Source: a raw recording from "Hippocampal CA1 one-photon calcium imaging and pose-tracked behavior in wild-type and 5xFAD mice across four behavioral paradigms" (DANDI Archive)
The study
The collection of 201 sessions from 47 mice was made for asking how CA1 cells represent place, movement, objects and context across days, genotypes and treatments (saline or the NMDA-receptor antagonist MK-801), in open fields and a contextual fear task.

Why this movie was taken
It is the 5-min pre-exposure session of the fear task, a week before any shock or injection. Mouse F53 is a wild-type male, 11 months old, freely moving; its later MK-801 assignment does not apply yet. Dorsal CA1 is imaged through a GRIN lens with a head-mounted miniscope; GCaMP6s brightens as calcium rises. Left: fluorescence, fixed contrast. Right: local dF/F above each pixel's 30th percentile, diffuse background removed, black 0 to white +51.2%; field-wide changes show only on the left. Pixels 2.5 µm. The clip covers 59.43 s, starting 41 s into the session; 178 frames, about 0.34 s apart, each averaging 10 raw frames, so fast events are blurred. Rigid motion correction was applied (largest shift 3.8 px). The animal is not shown; the authors scored freezing at 40.5-42.1 and 45.7-46.8 s. The excerpt was not chosen for its content.

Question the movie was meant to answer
Which CA1 cells change in calcium, when, and does this relate to moving or freezing in a new chamber?

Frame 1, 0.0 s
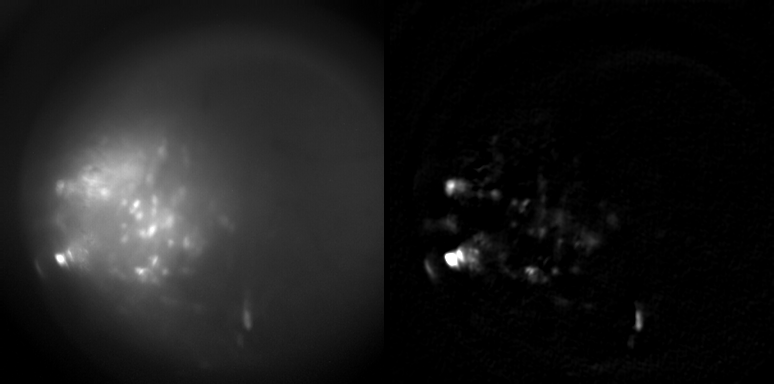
Dorsal CA1 pyramidal neurons are the likely main source of this signal: their bodies pack into a thin layer, and each admits calcium when it fires, especially in bursts, which GCaMP6s reports as a rise lasting a second or more. In other CA1 recordings, place cells fire in restricted parts of an environment while interneurons hold most neighbours quiet, so sparse, shifting activity is expected. NMDA receptors help stabilise such maps, but no drug or shock has been given; this session probes how CA1 represents a chamber the mouse is still exploring, and whether moving or freezing changes which cells are active.

The population is now in a sparse state, with no freezing scored. Two adjoining sources at the cluster's outer margin have calcium far above their own baseline, at the top of the dF/F scale, and another on the same margin is strongly raised. A smaller group and an isolated elongated source, perhaps a cell distorted near the lens edge or a process, are moderately raised. Many cells bright in raw fluorescence are nearly dark in dF/F, so their brightness reflects indicator level or resting calcium rather than current firing. The soft glow around active cells probably mixes neuropil and out-of-focus neurons. The cell-free side cannot be called silent, since expression or focus may be lacking there.

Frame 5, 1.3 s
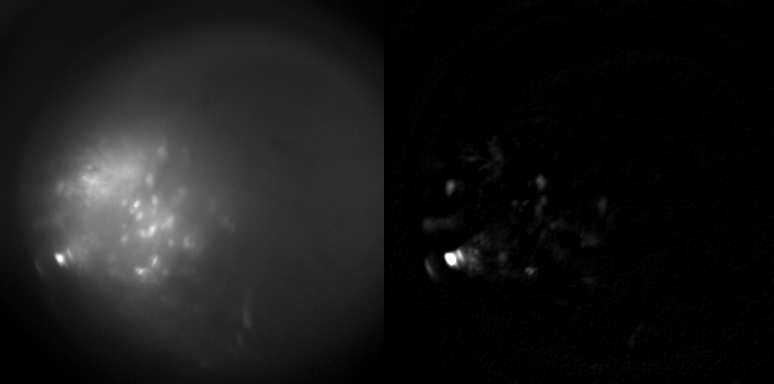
CA1 activity is turning over from cell to cell: most of the sources active at the start are recovering while a few others switch on. The elongated source falls nearly to baseline within 1.3 s, and the upper margin source and the smaller lower group fade more gradually. These smooth declines fit firing that has stopped or slowed, with pumps and exchangers clearing calcium and GCaMP6s releasing it.

Between the two bright margin sites, another source peaks at 0.3 s and then decays, probably after a brief burst. Deeper in the cluster, one cell rises by 0.3 s and stays raised, and a weaker source appears near the inner edge by 0.7 to 1.0 s. The brightest margin cell stays at the display ceiling, so its trend is hidden, though its adjoining source dims.

Such staggered timing argues against one shared population burst. Changing position could drive it, but without the mouse's path, place coding remains a guess; no freezing is scored here.

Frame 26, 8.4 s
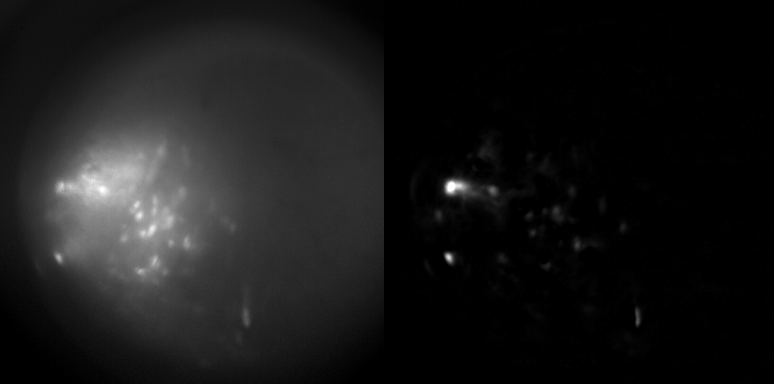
Individual CA1 neurons are reactivating on their own schedules. The elongated source, at baseline until 2.7 s, switches on at 3.0 s and stays high to 6.4 s, with a faint oblique process and lateral streaks, before fading by 7.4 s. That plateau probably reflects repeated firing rather than one brief burst. The upper margin cell rises abruptly at 4.0 s, recovers, then rises more strongly by 8.4 s. The source between the margin sites has also flared briefly at 3.4 to 3.7 s.

A deeper cell switches on by 3.7 s, apparently continuous with a thin, bent process that is clearest around 5.0 s. Both fall by 6.0 s, the body losing about 70% of its peak rise and the far part of the process nearly all of it, and both return at 6.4 to 7.1 s. Rising and falling together twice supports one neuron and its dendrite over aligned neuropil or a second cell, although a brief focus change could deepen the dip.

The lower margin cell declines over several seconds, suggesting a large calcium load or tapering firing. Meanwhile several cluster cells rise weakly by 7.4 to 8.4 s. No freezing is scored, so these shifts need no change in freezing state.

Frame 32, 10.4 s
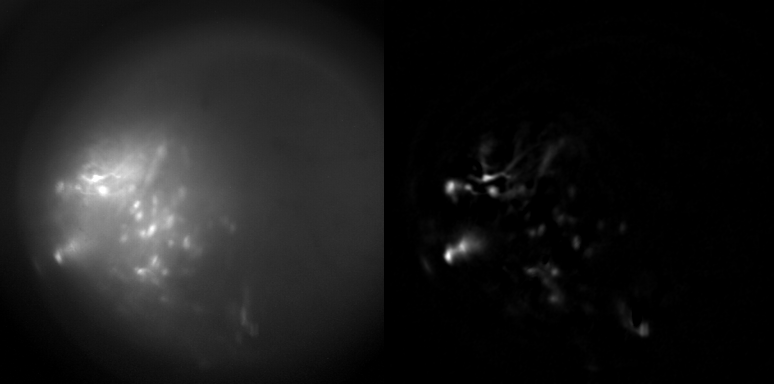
Several CA1 neurons now join in within about a second, and calcium fills their processes as well as their bodies. The deeper cell brightens by 9.4 s, as strands extending inward from it light up; they strengthen through 10.1 s, with a beaded thread toward the upper margin cell. By 10.4 s a different branched arbor, with a bright node, switches on beside it. This branching supports the earlier dendrite reading over aligned neuropil. Back-propagating spikes or dendritic spikes could open calcium channels here, but frames this slow cannot show direction. A focus shift could also reveal processes, though the stable cluster cells make that less likely.

Near the lower margin cell, diffuse signal builds from 9.1 s and resolves into a second source, probably a neighbour. The elongated source has faded by 9.1 s; a separate source beside it and a lower cluster group rise at 9.7 s. The upper margin cell recovers meanwhile, so this is partial co-activation, without scored freezing.

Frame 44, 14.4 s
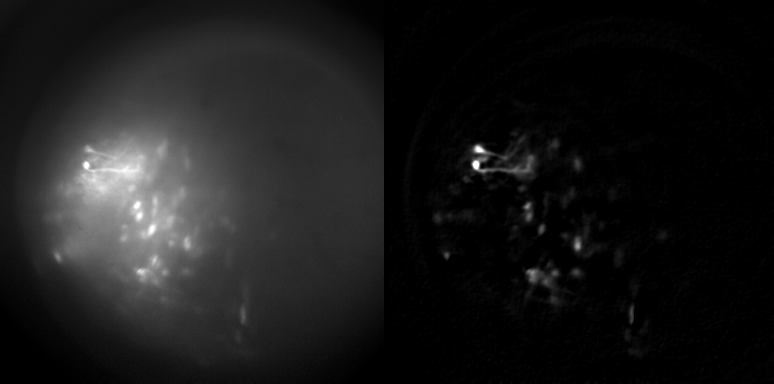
Activity passes to a different set of CA1 neurons, and two previously quiet cells switch on almost together. Between 14.1 and 14.4 s, a single frame step, two compact bodies above the deeper cell become very bright, each with a thin process running inward; the processes bend and approach one another. They are probably neighbouring pyramidal cells bursting strongly enough to load their dendrites, perhaps through shared input, though one pairing cannot show that.

The branched arbor strengthens until 11.8 s, then fades. The deeper cell dims first, rebounds at 12.1 to 13.1 s with a long curved process, and loses most of that signal by 13.8 s. Their separate timing suggests two neurons. Such a quick loss fits thin processes clearing calcium, although a brief focus change could contribute.

The lower margin pair decays steadily, while another margin source with a diffuse inward plume appears at 12.8 s, peaks at 13.1 s and fades. Several cluster cells and the elongated source rise late. No freezing is scored.

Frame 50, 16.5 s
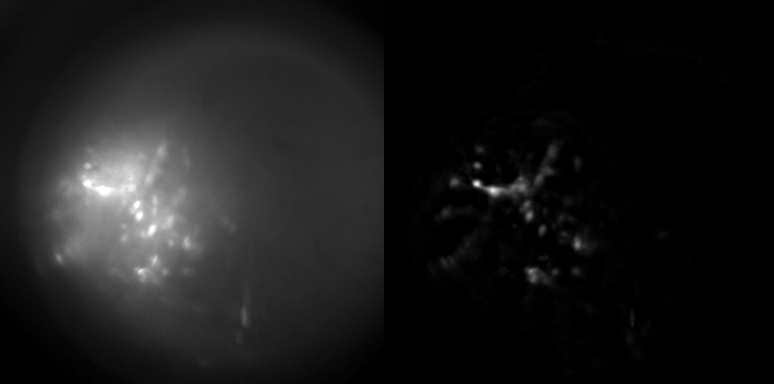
CA1 activity passes from the paired neurons to neighbours just below them, again loading long processes with calcium. The pair stays bright to 14.8 s, then decays together over the next 1.5 s. The upper cell's process is almost gone by 15.4 s and the lower cell's by 16.1 s, while both bodies remain visible. That order, with the bodies holding position, supports faster dendritic clearance over a focus change.

A margin source and its diffuse inward plume brighten abruptly at 15.8 s, then fade. At 16.1 s a body at or near the deeper cell's site switches on with a distant strand; by 16.5 s a second bright spot joins on its marginal side, and a thick, branching path links them. This could be two neurons firing in close succession, or one cell and its dendrite. Such repeated inward-running processes suggest apical dendrites viewed obliquely, though this is a guess.

The lower cluster group stays raised while the elongated source fades. No freezing is scored.

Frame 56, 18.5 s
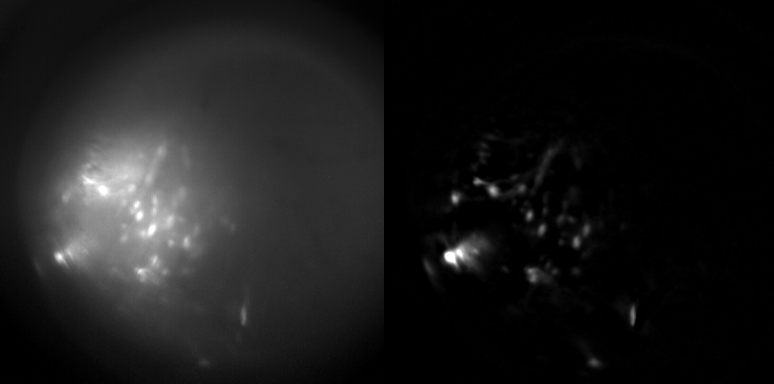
Calcium activity returns to the lower margin in two steps, in what are probably two neighbouring cells, while a previously quiet peripheral source has its own brief event. At 16.8 s a body about 18 µm from the lower margin cell brightens with a prominent inward plume, and both decline steadily to 17.8 s. The lower margin cell itself then switches on at 18.1 s and reaches the display ceiling by 18.5 s, with an adjoining lobe. The two peaks stay at separate places, so this looks like one neuron firing after another rather than a weak and then a strong burst of the same cell. The first plume outshines its small body, so it may include out-of-focus dendrites or neuropil.

The far peripheral source appears at 16.8 s, peaks at 17.1 s with a tail toward the cluster, then decays.

As the thick path dims, it separates by 17.5 s into two bodies with distinct thin processes, favouring two neurons over one cell and its dendrite. A long curved process strengthens again by 18.1 s, suggesting renewed firing in at least one cell. The elongated source also rises slightly, while the lower cluster stays raised. No freezing is scored.

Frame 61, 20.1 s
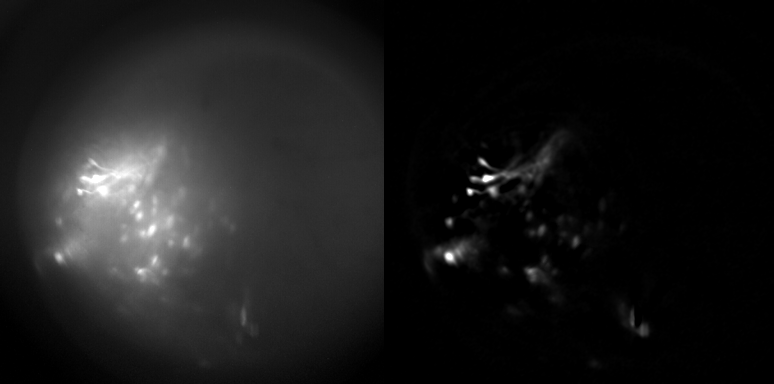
A local group of neighbouring CA1 neurons is recruited one after another, each filling an inward-running process with calcium. The first switches on by 18.8 s with a fan of strands and stays bright; its node and branches match the arbor that lit up from 10.4 s, so it is probably that same neuron firing again. A more marginal neighbour appears faintly at 19.5 s and is intense by 19.8 s, with a long process. By 20.1 s two more bodies join, one above and one beside the first, and their processes converge into a bundle. Several cells with similarly directed processes strengthen the guess that these are apical dendrites.

Onsets spread over about 1.3 s are too slow for a single sharp-wave ripple, which lasted about 50 ms in rat CA1 (PMC4836732). Overlapping place fields or shared input are possible, but the path is unknown.

The lower margin cell stays high but is already declining in raw fluorescence. Its plume brightens again at 19.8 s as a smaller body about 30 µm nearer the rim switches on, so that neighbour's dendrites may supply part of it. A new source beside the elongated one rises from 19.5 s as the latter dims. No freezing is scored.

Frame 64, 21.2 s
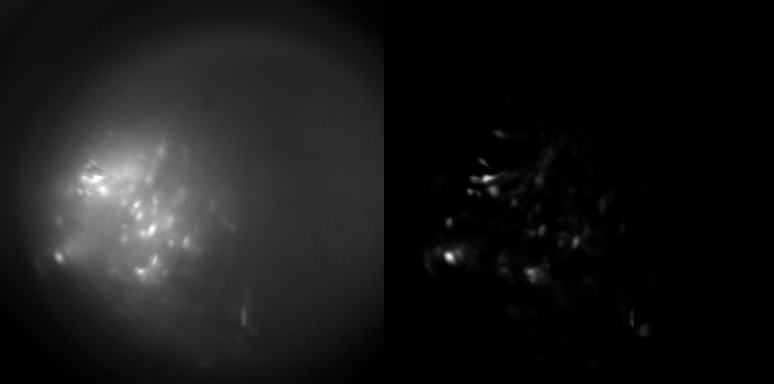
The recruited CA1 group is recovering together, with no strong new burst replacing it. The converging bundle fades from 20.5 s and is almost gone by 21.2 s, while the bodies it comes from dim but stay visible in place. This again fits thin dendrites clearing calcium faster than somata. The cells switched on one after another yet decline over the same second, so their firing probably tapered at about the same time, through lost shared input or local inhibition; neither is measured here. The most marginal neighbour loses its signal faster than the brightest body, which suggests a smaller calcium load or an earlier stop.

A weaker elongated source switches on above the group by 20.8 s and then starts to dim. A small body also emerges where the bundle passed, either newly active or unmasked.

The lower margin cell stays strongly raised as its plume fades, which could mean dendritic clearance or a separate source. The lower cluster remains moderately active. No freezing is scored.

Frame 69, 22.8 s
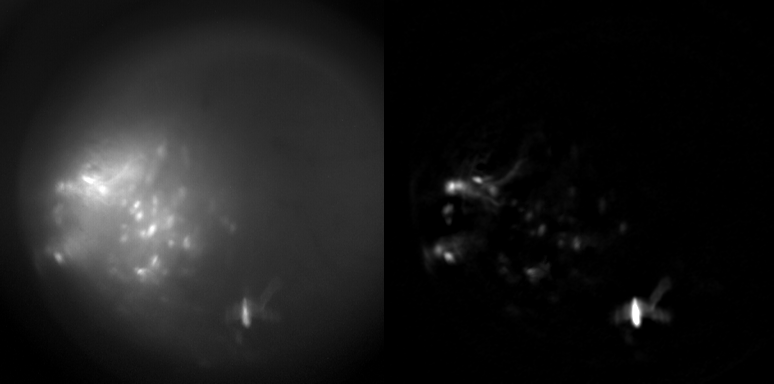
CA1 neurons around the margin fire again in staggered bursts, ending the brief recovery. The strongest is the elongated source: at baseline at 22.2 s, it rises by 22.5 s and reaches the display ceiling by 22.8 s, with an oblique process and lateral streaks. So large a rise within 0.7 s probably reflects a burst of spikes. Its peak, process and streaks match those of the 3.0 to 6.4 s episode closely, so this is probably the same neuron firing again, with a dendrite, although lens-edge distortion could create some of the streaks.

Two margin bodies above the lower margin cell rise from 21.5 s with a broad inward plume, which is nearly gone by 22.8 s while the bodies remain visible. The lower margin plume also strengthens at 22.2 s as the small body nearer the rim brightens again, while the main lower margin cell does not, tying the plume more closely to that neighbour. In the previously recruited group, one body rebrightens at 22.5 s beside a curved process. By 22.8 s the upper margin cell switches on with a spray of strands like that of its 8.4 s burst. No freezing is scored.

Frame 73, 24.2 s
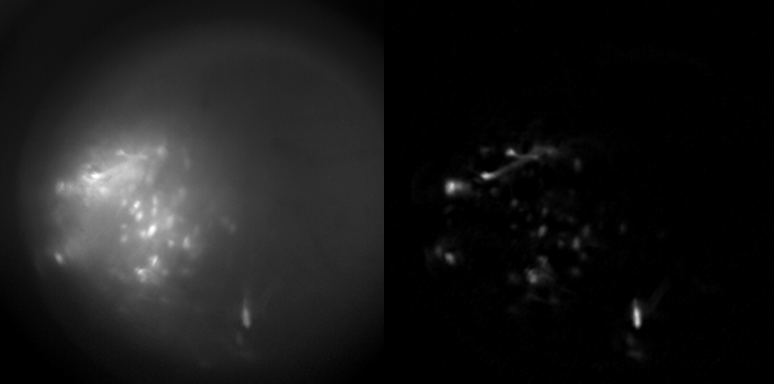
CA1 activity moves to two neurons in the upper part of the field, as the cells that burst at 22.8 s recover. The upper one switches on by 23.5 s with a thin inward process. The lower one, beside the branched arbor's node, follows by 23.8 s and strengthens to 24.2 s, when a thick, straight process from it meets the first cell's. The arrangement resembles the pair seen at 14.4 s, but the upper body lies about 80 µm deeper into the cluster than that pair, so this is a different pair. Two separate couples of neighbours firing within a frame or two of each other would suit local shared input or overlapping place fields, though chance is not excluded.

The upper margin cell peaks around 23.2 s. Its strands are nearly gone by 23.8 s while its body stays bright, again fitting faster dendritic clearance. The elongated source declines more slowly from the display ceiling, its oblique process and streaks fading with it, as a faint source below it becomes clearer.

One cell at the lower cluster's upper edge rises from 23.5 s, with weak strands beneath the cluster, while the lower margin plume fades. No freezing is scored.

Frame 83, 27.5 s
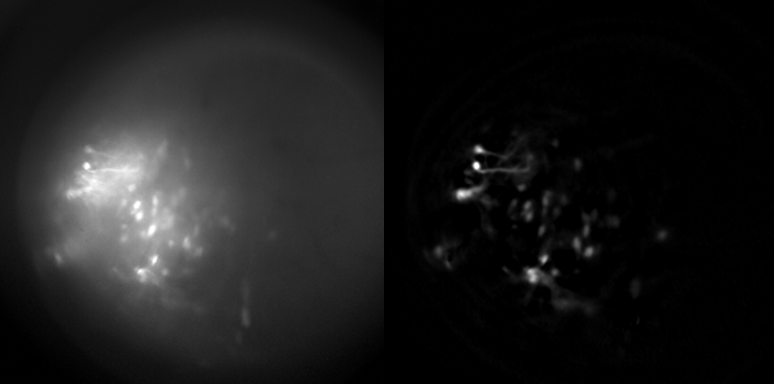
CA1 activity passes from the elongated source to the lower margin plume, then to a new group near the upper margin. The paired neurons' processes dim sharply by 24.8 s while both bodies stay visible. Meanwhile the elongated source, still decaying, jumps back to the display ceiling with its oblique process. This is probably a second burst added before calcium had cleared; the source is back at baseline by 27.5 s.

The lower margin plume builds from 25.2 s, peaks around 25.9 s and fades, together with the small body nearer the rim. Its broad, striated form probably combines that cell's dendrites with those of others or neuropil.

Many central cluster cells rise modestly from 25.9 s, their average roughly doubling by 27.5 s, a broader recruitment than before, though a small focus change could add to it. By 27.5 s the lower cluster has strengthened, with branching strands and a diffuse inward extension. Three upper-margin bodies also switch on in one frame step, within about 0.3 s. Two are the pair of 14.4 s, at the same places with the same processes. A repeated joint onset makes shared input or overlapping place fields more likely than one coincidence did. No freezing is scored.

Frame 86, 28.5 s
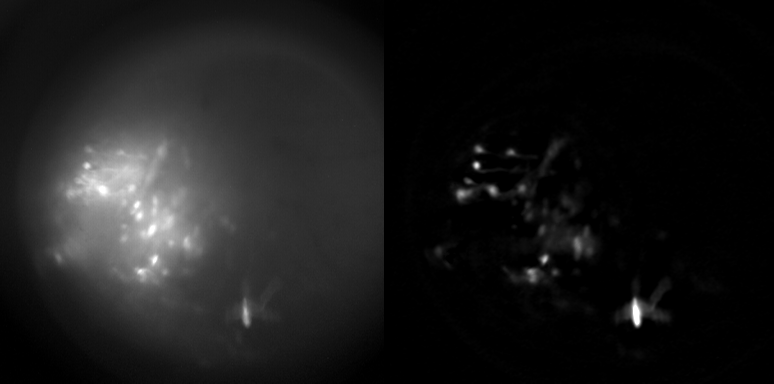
CA1 activity spreads inward from the upper margin group while the elongated source fires again. A fourth margin body switches on with a process by 27.9 s. Deeper bodies then brighten from 28.2 to 28.5 s: the deeper cell, a body farther along its process, and the upper cell of the 23.5 s pair. The first cells' processes dim meanwhile and their bodies stay visible. This extends the staggered recruitment of neighbours, though a sweep along the tissue need not mean a travelling wave.

The elongated source, at baseline until 27.9 s, reaches the display ceiling by 28.5 s. The same oblique process and lateral streaks return as at 3.0, 22.8 and 24.8 s, making one recurrently bursting neuron more likely than chance overlap.

A broad oblique band appears above the cluster from 28.2 s as the deeper cell fires. It follows the course of that cell's bent process seen at 4.7 and 10.1 s, so it is probably the far part of that dendrite, perhaps bundled with others. The central cells dim as diffuse signal surrounds the inner group, fitting neuropil or deeper neurons, though a small focus change could contribute. The lower cluster's inward extension fades faster than its bodies. No freezing is scored.

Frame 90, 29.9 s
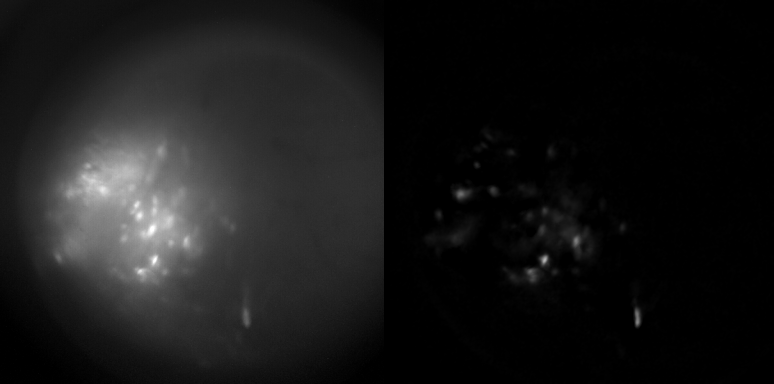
Most of the recently active CA1 neurons are now recovering, and no comparably strong group has replaced them. The elongated source holds at the display ceiling until 28.9 s, then falls steeply by 29.9 s; its oblique process and lateral streaks fade below detection while the body stays raised. This fits a brief burst followed by calcium clearance.

The upper margin cells lose their processes by about 29.5 s as their bodies dim more slowly. The broad oblique band fades alongside them, leaving only a faint spot, so its kinetics favour bundled dendrites over newly active bodies. The two brightest bodies below them decay more slowly, perhaps from larger calcium loads. The lower cluster's brightest cell stays raised, so recovery is selective, and a focus change is unlikely to explain it all.

By 29.9 s, a diffuse plume reappears inward of the lower margin without a strongly active body, again suggesting dendrites, neuropil or deeper cells. A small peripheral source also rises weakly from 29.2 s. No freezing is scored.

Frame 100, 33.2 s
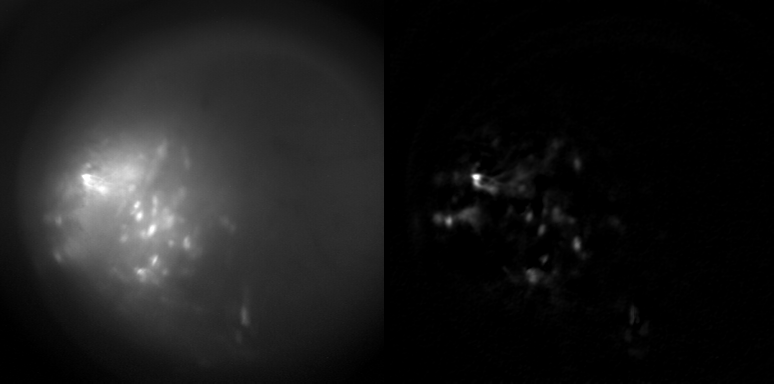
CA1 passes through a quiet spell, then a margin neuron bursts and fills its dendrites. From 30.6 to 31.6 s most cells keep fading. The elongated source is the exception: it brightens again with faint oblique processes until 30.9 s, then decays. By 31.9 s a blurred signal beside and below it replaces it, probably from overlapping neighbours near the lens edge.

Near the upper margin, a faint inward strand at 31.6 s becomes, by 31.9 s, a very bright body with a long curved process. Body and process match the thick path of 16.5 to 16.8 s, so probably the same neuron fires again. The process dims by 32.6 s. At 33.2 s a second body, about 15 µm away, switches on abruptly beside it with several splayed strands, so an adjoining cell has joined rather than the first cell loading other branches.

The two margin bodies above the lower margin cell follow: one rises by 32.6 s, then a second alongside, with an inward plume, by 33.2 s, while the lower margin cell itself stays at baseline. This plume accompanies active bodies, so their dendrites may contribute. The lower cluster's brightest cell declines, while a cell at the inner edge stays raised. No freezing is scored.

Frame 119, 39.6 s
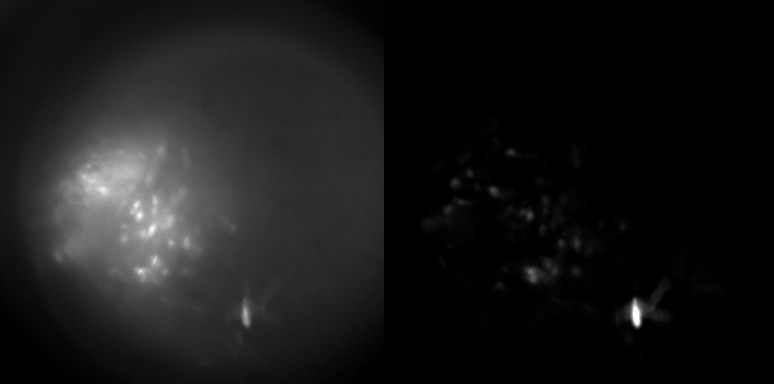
One recurrently bursting CA1 neuron now dominates as activity elsewhere flares and subsides. The elongated source peaks at 33.9 s, is nearly at baseline by 35.3 s, then switches on again at 36.6 s and stays bright to 39.6 s, each time with its oblique process. That second episode probably needs repeated firing, and its process brightens again at 37.9 and 39.6 s.

At the upper margin, the splayed-strand source resolves into stacked bodies by 34.2 s, confirming adjoining cells. By 35.9 s a lower-margin body lights up with a fan-shaped plume, while a lower-cluster cell extends calcium along a process that fades before its body. The broad oblique band returns from 36.6 s together with the deeper cell, and joins it along the same bent course as before, supporting its origin as that cell's dendrite; both fade by 37.6 s. An upper-margin neuron with a long curved process appears at 38.3 s, then dims.

Freezing is first scored at 40.5 s, so the elongated source's sustained activity began almost 4 s beforehand.

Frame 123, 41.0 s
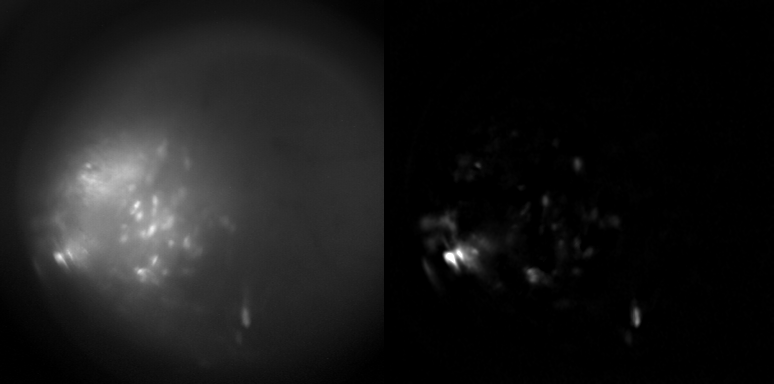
CA1 activity switches from the elongated source to the lower margin group around the onset of scored freezing at 40.5 s. The elongated source's oblique process is weaker by 40.3 s and gone by 40.6 s, while its body decays more slowly to 41.0 s, so its firing probably tapered before freezing began.

At the lower margin, a faint inward plume with fine strands appears by 40.6 s. By 41.0 s adjacent bodies beside it are at the display ceiling, with a diffuse source above; a streak farther out toward the lens rim tracks the main body and is probably its smeared light. The near-synchronous rise fits neighbours bursting together and loading dendrites and neuropil. The fainter early plume could be dendritic calcium preceding the bodies, though averaging blurs that order and a small focus shift at the halt could contribute.

This group also fired without freezing earlier, so its burst is not specific to it. With no shock given, the freezing score may reflect a pause rather than fear. The lower cluster stays raised, while a cell on the cluster's upper inner side rises from 40.0 s, before freezing.

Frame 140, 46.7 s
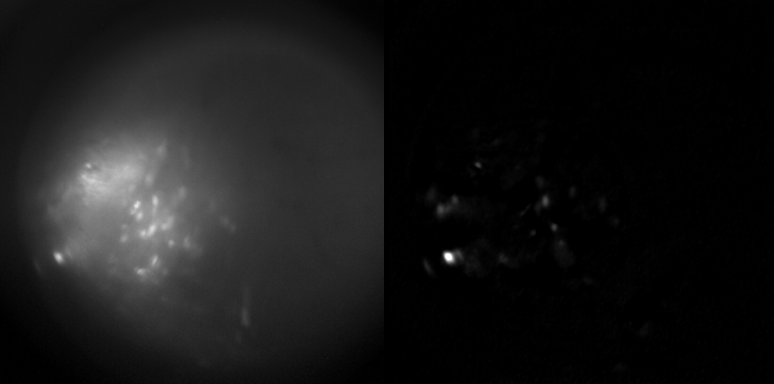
The lower margin neurons keep a large calcium load while the elongated source fires between the two scored freezing bouts. The lower margin bodies and inward plume are strongest around 41.6 s. The adjoining body and plume then subside by 45.7 s, but the brightest body remains at the display ceiling at 46.7 s. Its raw fluorescence takes about 4 s to lose half its rise, roughly twice as long as after its 18.5 s burst, so firing probably continued and tapered.

The elongated source, still bright as the first bout began, is nearly at baseline by 42.0 s. It rises at 42.3 s, within a frame of that bout's end at 42.1 s, and reaches the ceiling with its oblique process by 42.6 s. It sinks to under half by 44.0 s, rebounds briefly at 44.7 s, and is already falling before freezing resumes at 45.7 s, reaching baseline during the bout. This could reflect movement-dependent firing, but the cell has also fallen silent without freezing, and two bouts cannot separate movement from position.

Two margin bodies above the lower group switch on with a plume by 45.7 s; the plume fades first. The lower cluster falls to baseline after 42.0 s. Several small central bodies stand out slightly more by 45.7 s, through modest activation or sharper focus.

